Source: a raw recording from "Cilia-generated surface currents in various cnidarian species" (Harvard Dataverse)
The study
Live cnidarians of many groups (corals, anemones, corallimorpharians, zoanthids, octocorals, hydrozoans, scyphozoans, cubozoans, a staurozoan) were filmed after a concentrated suspension of fluorescent beads was applied, to trace any water movement along the body surface. There are usually three specimens per species, with no recorded treatments or controls.

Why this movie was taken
It is the raw recording of specimen #1 of the box jellyfish Tripedalia cystophora, as part of the species survey; it was not chosen for what it shows. Whether polyp or medusa was filmed, the orientation, and when the beads were added are not recorded. Beads (63-75 µm) are the bright dots, clumps or clouds, and discs when out of focus, in magnified colour video under red fluorescence lighting; glow enlarges them. Cilia are not labelled and no tissue stain is recorded; other objects may be substrate, dish or tools. Single view, 300 frames 0.0667 s apart, 11.0 to 31.0 s of a 31 s video (its last part), every second frame kept, shrunk 4.5x, contrast unchanged; µm/pixel unknown. Beads can also move by sinking, leftover flow or the animal's own movement, or stick in mucus; whole-view shifts and focus or brightness changes can come from the camera or operator.

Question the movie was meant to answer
Do the beads reveal any water movement along the animal's surface, and if so, where and in which direction?

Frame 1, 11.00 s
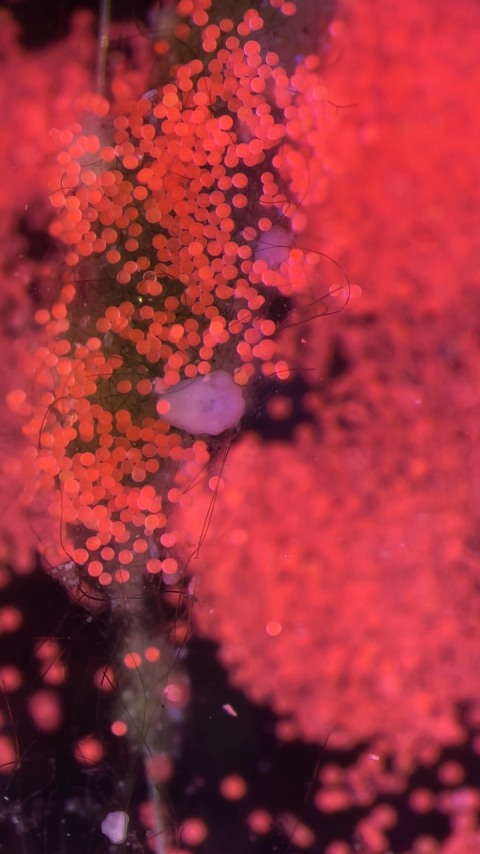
The animal is the box jellyfish *Tripedalia cystophora*, a cnidarian built from two epithelia, an outer epidermis and an inner gastrodermis, separated by mesoglea. In cnidarians generally, many epithelial cells carry a motile cilium, and where these beat in a coordinated direction they can drive water or mucus along the surface. The experiment asks whether this species drives a surface current strong enough to carry 63–75 µm beads, a demanding test because such beads are large and can sink or stick.

The animals are probably the smooth, pale bodies on the olive, filament-covered strand, which looks like overgrown substrate. The largest is about six bead diameters long (roughly 0.4 mm). It tapers onto the strand at one end and swells at the other into a rounded, lobed margin, with dark specks inside, as a polyp with withdrawn tentacles would. Grown polyps of this species usually have 7–9 tentacles (PMC4105575). In a related cubozoan, *Carukia barnesi*, a calyx about a third of a millimetre long sits on a contractile stalk, and the polyp's whole outer surface is ciliated (PMC4783009). No extended tentacles or medusa bell are visible, so the identification stays probable.

Beads already lie densely on the strand, with blurred banks at other depths and one bead resting on the body's tapered base. This looks like settling or adhesion, but a single frame cannot establish flow.

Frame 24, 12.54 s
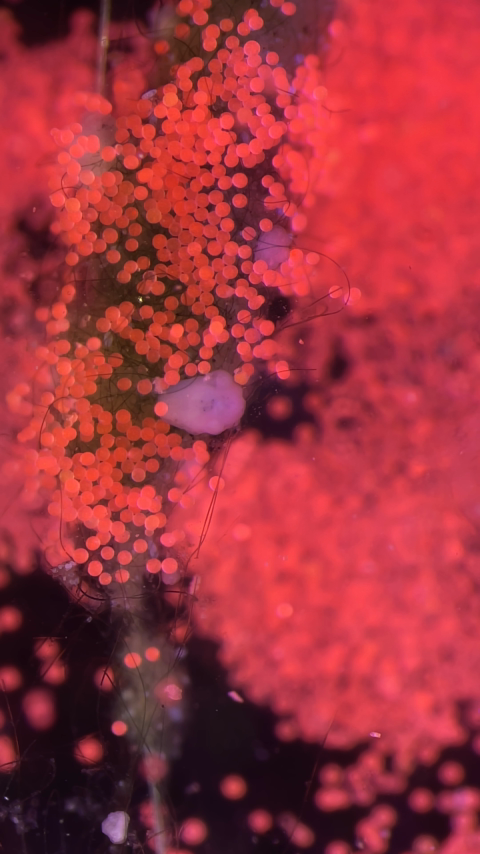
The water is moving slowly in more than one direction above the probable polyp and its substrate, while nearly all the beads lying on the strand stay put. A free bead over the neighbouring bank travels about one and a half bead diameters away from the strand's narrow end, roughly 60-65 µm/s if it is near its nominal size, and two small flakes drift in broadly the same direction. Over the same bank, a few blurred particles travel the other way, toward the strand and its narrow end, at similar speeds. Two opposite streams over one place mean that the water is layered by depth. Nothing moves in pulses, so there is no sign of bell beats or twitches.

A few blurred beads beside the narrow strand shift slightly sideways, away from the bank. One focused bead does move: the bead on the pale body's tapered base slides about a fifth of its diameter toward the body's edge, roughly 9 µm/s, while the body itself scarcely changes.

Leftover circulation from adding the beads is the simplest explanation for the free particles. The sliding bead could be rolling downhill, or being carried by mucus or cilia; one bead cannot separate these.

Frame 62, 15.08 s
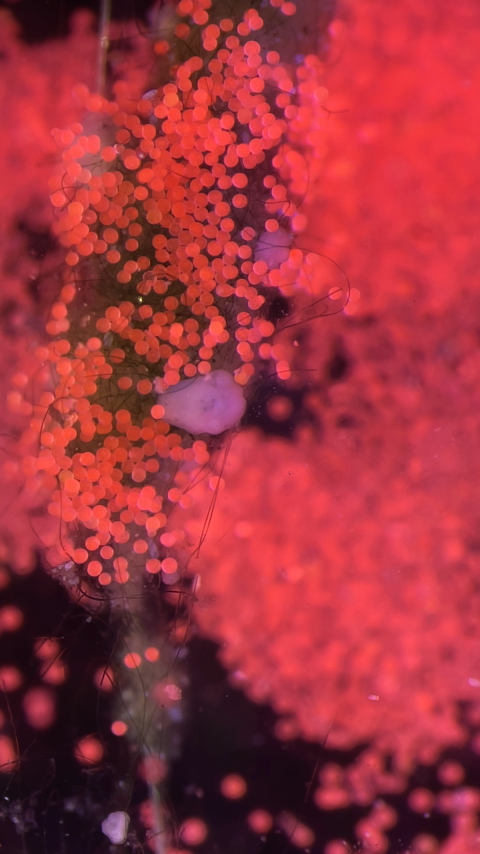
The large pale body, probably a contracted polyp, shows no twitch, so no muscular pulse explains the drift around it; its tissue shifts outward by only about 4 µm. At its tapered base a bead keeps sliding off, by about a third of its diameter in 2.5 s (roughly 8-9 µm/s at nominal bead size). A second bead does much the same on the smaller pale body farther along the strand, moving about 0.4 diameter along its margin and away from the strand (about 11 µm/s). Near the lower edge of the dense layer, another bead shifts nearly half its diameter toward the strand's narrow end and comes to overlap a neighbour, while most beads around all three stay put.

The free bead over the neighbouring bank still moves steadily away from the narrow end at about 70 µm/s, and the flakes broadly share its direction, while a pale blurred particle over the same bank runs the opposite way about as fast. This fits slow recirculation sheared between depths.

Two beads leaving pale bodies could hint at transport on their surface, but they go in different directions, singly, and no train of beads follows either. Rolling off rounded bodies, or a tug from mucus or filaments, explains them equally well.

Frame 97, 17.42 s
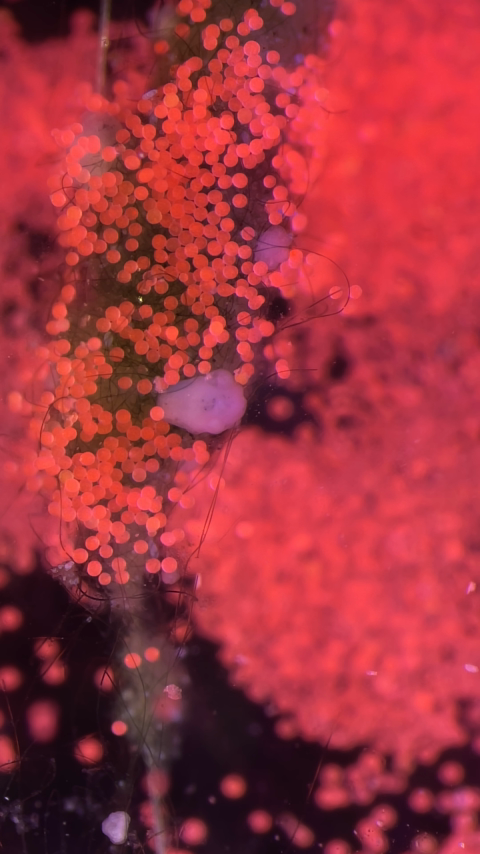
The water now shows a clearer two-way motion around the strand, still without any sign that the animal's surface is driving it. Three blurred beads, two over the narrow strand and one several bead diameters out in open water, glide together toward its narrow end. Each covers about one bead diameter in 2.3 s, roughly 25-30 µm/s at nominal size. Over the neighbouring bank one flake moves the opposite way at about 50 µm/s while blurred particles at another depth travel with the three beads.

Because the distant bead keeps pace with those over the strand, a slow current between depths is more likely than a thin ciliary layer hugging the epidermis. Shared sinking is also possible, since the camera's tilt is unknown. Tiny specks just off the probable polyp's broad end, presumably its mouth end, creep only about 6 µm/s toward it, so the water next to the body is nearly still.

Most focused beads on the strand hold position. The slide of the bead at the body's base almost stops, moving about a tenth of a diameter. The bead on the smaller pale body moves a further half diameter, now turning toward the strand's wide end and joining a group of beads there. The two take different directions and timings, which suits rolling or snagging better than a steady ciliary stream. The large body shows no abrupt change, although its tissue again shifts outward by about 3 µm.

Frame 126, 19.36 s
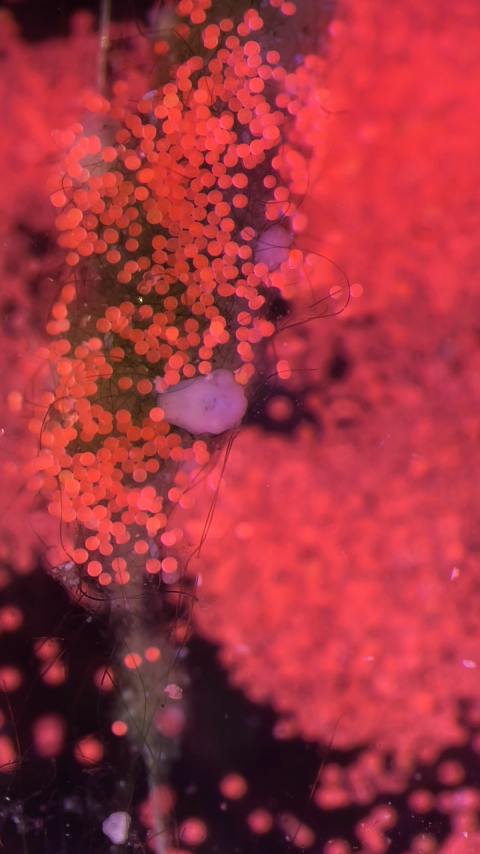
The water keeps up its slow layered circulation, and the surface beneath it still shows no sign of driving it. The same three blurred beads continue toward the strand's narrow end, each covering a little over one bead diameter in 1.9 s (roughly 35-40 µm/s at nominal size), slightly faster than before and now leaning sideways toward the bank. The open-water bead again keeps pace with the two over the strand, whereas ciliary flow would normally weaken with distance from the epidermis.

Over the bank, blurred particles run the same way as these beads at 50-60 µm/s while a flake heads the opposite way at about 50 µm/s. Farther up, specks on the flank away from the bank move in toward the wide part of the strand at about 10 µm/s and pass obliquely over it toward its wide end. Shared sinking alone would not send particles in so many directions, so layered circulation is needed, though sinking may add to the beads' motion.

Nearly all focused beads on the strand remain fixed, and the bead at the probable polyp's base has almost stopped. The body's tissue keeps moving outward by a few micrometres, away from a base that stays put. That is too slow to drive the water, but could be a gradual relaxation of the polyp.

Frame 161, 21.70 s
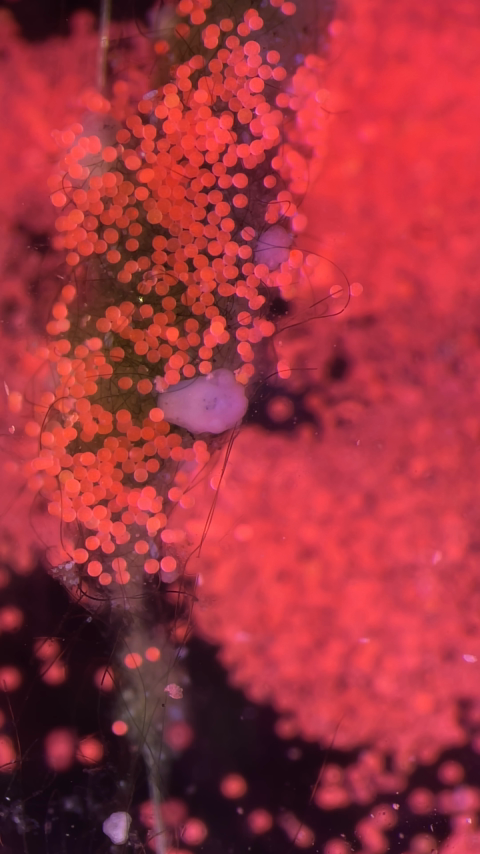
The water goes on circulating slowly in layers, with no sign that the animal's epidermis is driving it. The three blurred beads again travel together, each moving about 1.2 bead diameters obliquely toward the strand's narrow end in 2.3 s (roughly 35 µm/s at nominal size). Their paths are nearly parallel whether they are over the strand or in open water. A flake over the neighbouring bank still heads almost exactly the other way, at about 50 µm/s. Specks beside the narrow strand cross it sideways at a speed close to that of the beads. If they share the beads' layer, which their focus cannot establish, the beads' extra lengthwise motion could be settling added to a crosswise drift.

Around the wide part of the strand the pattern differs: specks approach it from both flanks. They come in at about 18 µm/s on one side. On the bank side they slow from about 40 µm/s a few bead diameters off the probable polyp's broad end to under 10 µm/s close to it. Water driven by cilia on the polyp would usually be fastest near the surface, so this looks like an outside flow being slowed by the body.

The body creeps outward by about 5 µm with its base fixed and shows no contraction. The bead at its base stays put. A few beads at the lower edge of the dense layer shift by a quarter diameter or less, in differing directions, which fits tugging by mucus or filaments.

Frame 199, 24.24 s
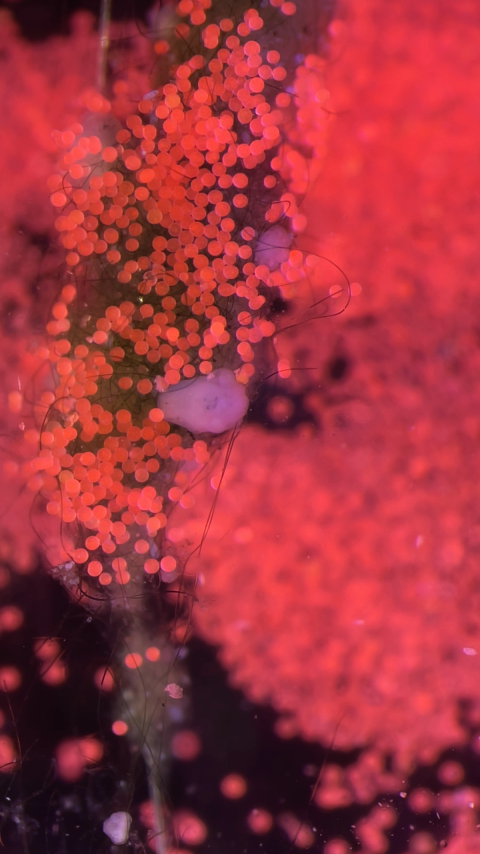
The water is still circulating slowly in layers and the beads give no sign that the epidermis drives it, but the three blurred beads no longer move as one. The open-water bead travels about one bead diameter in 2.5 s (roughly 30 µm/s at nominal size), turning more crosswise, while one over the narrow strand covers about 0.9 diameter (roughly 25 µm/s) on a steeper path toward the strand's narrow end. A current generated at the strand would normally be fastest nearest it, so this difference argues against that source, although the beads' depths are unknown. A blurred pale speck also runs obliquely toward the narrow end, faster than the beads, so bead sinking alone cannot explain that direction. Flakes over the bank still travel the other way.

Specks keep converging on the wide part of the strand, at about 20 µm/s from the flank away from the bank. On the bank side they slow from about 30 µm/s to about 10 µm/s as they near the probable polyp's broad end. Water that arrives from two sides must leave up or down. A weak plume over the dark strand, warmed by the lamp, is one guess; leftover eddies are another.

The body does not contract. It creeps outward by another 4 µm, while beads in focus along the strand stay put, probably settled or held by mucus.

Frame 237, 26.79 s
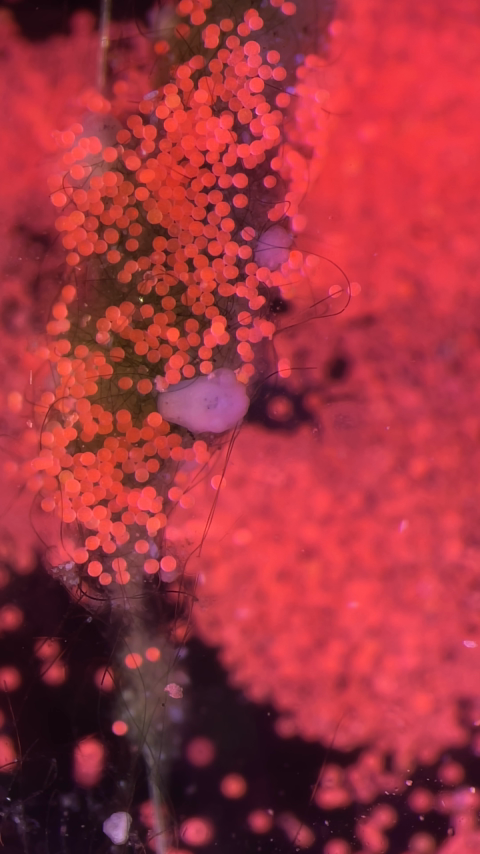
The water takes different courses along the strand, so no single current runs over the animal's surface. At the narrow end it drifts across the strand. On one side a blurred bead moves toward it and slides past a stationary neighbour, covering about 1.3 bead diameters in 2.5 s (roughly 35 µm/s at nominal size). On the other, a bead moves away at about 30 µm/s in nearly the same direction, whereas ciliary transport would be expected to follow a surface. At the wide part, particles instead approach from both flanks, at about 25 µm/s on each, and those nearest the probable polyp's broad end are slowest, at about 14 µm/s. Flakes over the bank travel obliquely opposite to the beads at the narrow end.

A tiny speck beyond the narrow strand leans slightly toward the wide end, while the beads lean toward the narrow end. Settling could add to the beads' motion, although depth differences could do the same.

The bead at the polyp's base starts moving again, after several seconds at rest, slipping about a third of a diameter off the body onto the beads below. A late, abrupt slip of one bead suits a lost foothold better than steady ciliary transport, perhaps helped by the body's own slow outward creep. The body does not contract, and most focused beads remain fixed.

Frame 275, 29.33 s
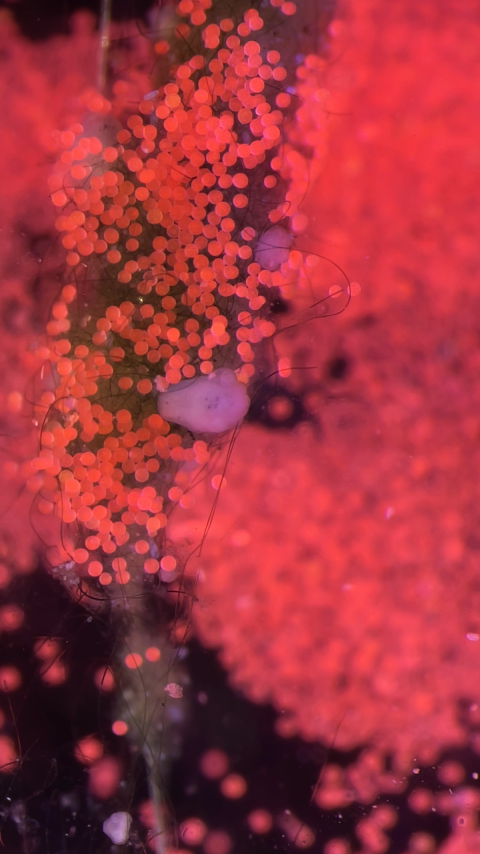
The water continues to stream across the narrow strand, with still no sign that the epidermis drives it. On one side a blurred bead slides clear of its stationary neighbour toward the strand. On the other side, one bead moves off into open water and another separates from a settled bead. All three travel about 1.3-1.5 bead diameters in 2.5 s (roughly 35-40 µm/s at nominal size), obliquely toward the narrow end. A small pale particle emerges beside a fixed flake on the strand and heads the same way at roughly 50-55 µm/s. Its lean toward the narrow end somewhat weakens the case that bead settling alone causes that lean, though slow swimming cannot be excluded. A flake over the bank still runs the opposite way, at about 35 µm/s.

Higher up, specks still close in on the wide part of the strand from both flanks. Those approaching the probable polyp slow from about 30 to 20 µm/s, which fits water arriving from outside rather than being pulled fastest at its surface.

The body creeps outward by about 5 µm without contracting. The bead that slipped off its base comes to rest among the strand's beads, and a neighbour is displaced by about a quarter diameter, probably pushed aside. Nearly all other focused beads stay put, so this interval gives no evidence of surface transport strong enough to move them. Weaker ciliary flow remains untested.

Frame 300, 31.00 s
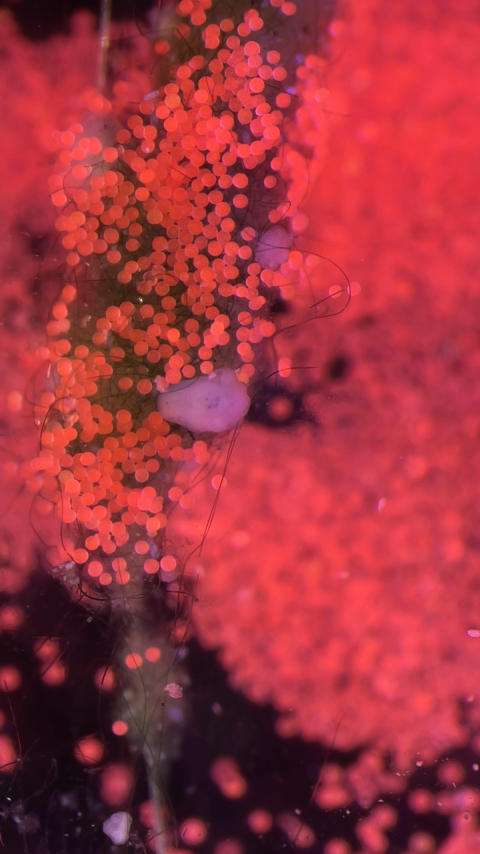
The water ends the recording still drifting in layers, with no sign that the epidermis drives it. On one side of the narrow strand a blurred bead continues toward it. On the other, one bead moves farther into open water and begins to overlap a stationary one, probably at another depth. Both travel about 0.8 bead diameter in 1.7 s, roughly 35 µm/s at nominal size, on nearly parallel paths leaning toward the narrow end. The pale particle holds the same oblique heading at about 50 µm/s, so passive drift at another depth now seems likelier than swimming, while a flake over the bank still goes the opposite way at about 35 µm/s. At the wide part of the strand, specks still move in from both flanks at about 25 µm/s.

The bead that left the probable polyp's base now shifts slightly back, by about a tenth of a diameter, so its motion is not one-way transport. The body has its base where it was at the start, but its tissue and broad end lie some 25-30 µm farther out, about 6% of its length. This is probably slow extension, or tilting, of a living polyp, and it shows no contraction.

The beads thus reveal water movement but no coherent surface current, although flow too weak to dislodge settled or stuck beads cannot be excluded.

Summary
In cnidarians generally, coordinated epidermal cilia can carry water or mucus along the body surface. Here the animals are probably the pale bodies on a filament-covered strand of substrate. The largest, about 0.4 mm long, has a tapered base and a lobed broad end, as a polyp with withdrawn tentacles would. In the related *Carukia barnesi*, polyps have a contractile stalk and a fully ciliated surface (PMC4783009). Nearly all focused beads on the strand hold position from 11 to 31 s, probably settled or held by mucus or filaments.

The water above them moves slowly in layers. At the strand's narrow end, three blurred beads slip sideways from 11 to 15 s, travel mainly toward the narrow end by 21.70 s, and cross obliquely in the opposite sense to their first slip by 26.79-31.00 s, at roughly 35 µm/s. Over the neighbouring bank, flakes run the other way at 35-50 µm/s, and early on blurred particles pass over the same place in the opposite direction. Around the wide part of the strand, specks come in from both flanks, most clearly from about 20 s, at 20-30 µm/s. The large body slowly extends or tilts outward, without any pulse or abrupt contraction.

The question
The movie answers partly. The beads show water movement, but no coherent current along an animal surface. Beads at the narrow end follow similar paths over the strand and in open water, and specks approaching the polyp's broad end slow down near it, from 30-40 to 8-20 µm/s. A ciliary current would usually be fastest close to the surface that makes it.

Two beads do leave pale bodies. One slides about one diameter off the large body's base in two steps, from 11 to 17 s and from 25 to 28 s, then shifts slightly back. The other crosses the small body's margin by 17 s, in a different direction. Rolling, or tugging by mucus or filaments, explains them at least as well as cilia. Weak flow is not excluded, and the animal's identity is probable rather than certain.

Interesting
First, the large body creeps outward at about 1.5 µm/s, 25-30 µm in all or some 6% of its length, while its base and the strand stay within about 2 µm. This is well above any shift of the view, so the body is probably a living polyp relaxing. Tilting is possible. The recording labelled specimen #2 seems to show the same strand and body with a more clearly lobed broad end, so it may not be an independent animal. Longer recording with gentle touch would test contractility.

Second, water enters from both flanks at the wide part of the strand, so it must leave up or down. Residual eddies, or warming of the dark strand by the lamp, are guesses; a ciliary pull is not excluded but is not supported by the slowing near the body. Few specks could be followed there in the #2 recording, and they show no matching inflow on the bank side. Filming the dish with the animals removed, with the lamp dimmed, and with small tracers at known depths would separate these.

Third, the largest pale body is nearly free of beads although the strand beside it is densely covered, and the one bead resting on its base slid off. Its epidermis may shed mucus or clear particles, but a smooth, steep surface could do the same. Confidence in a biological cause is low. Adding beads to live and fixed polyps, with cilia imaged, would test it.

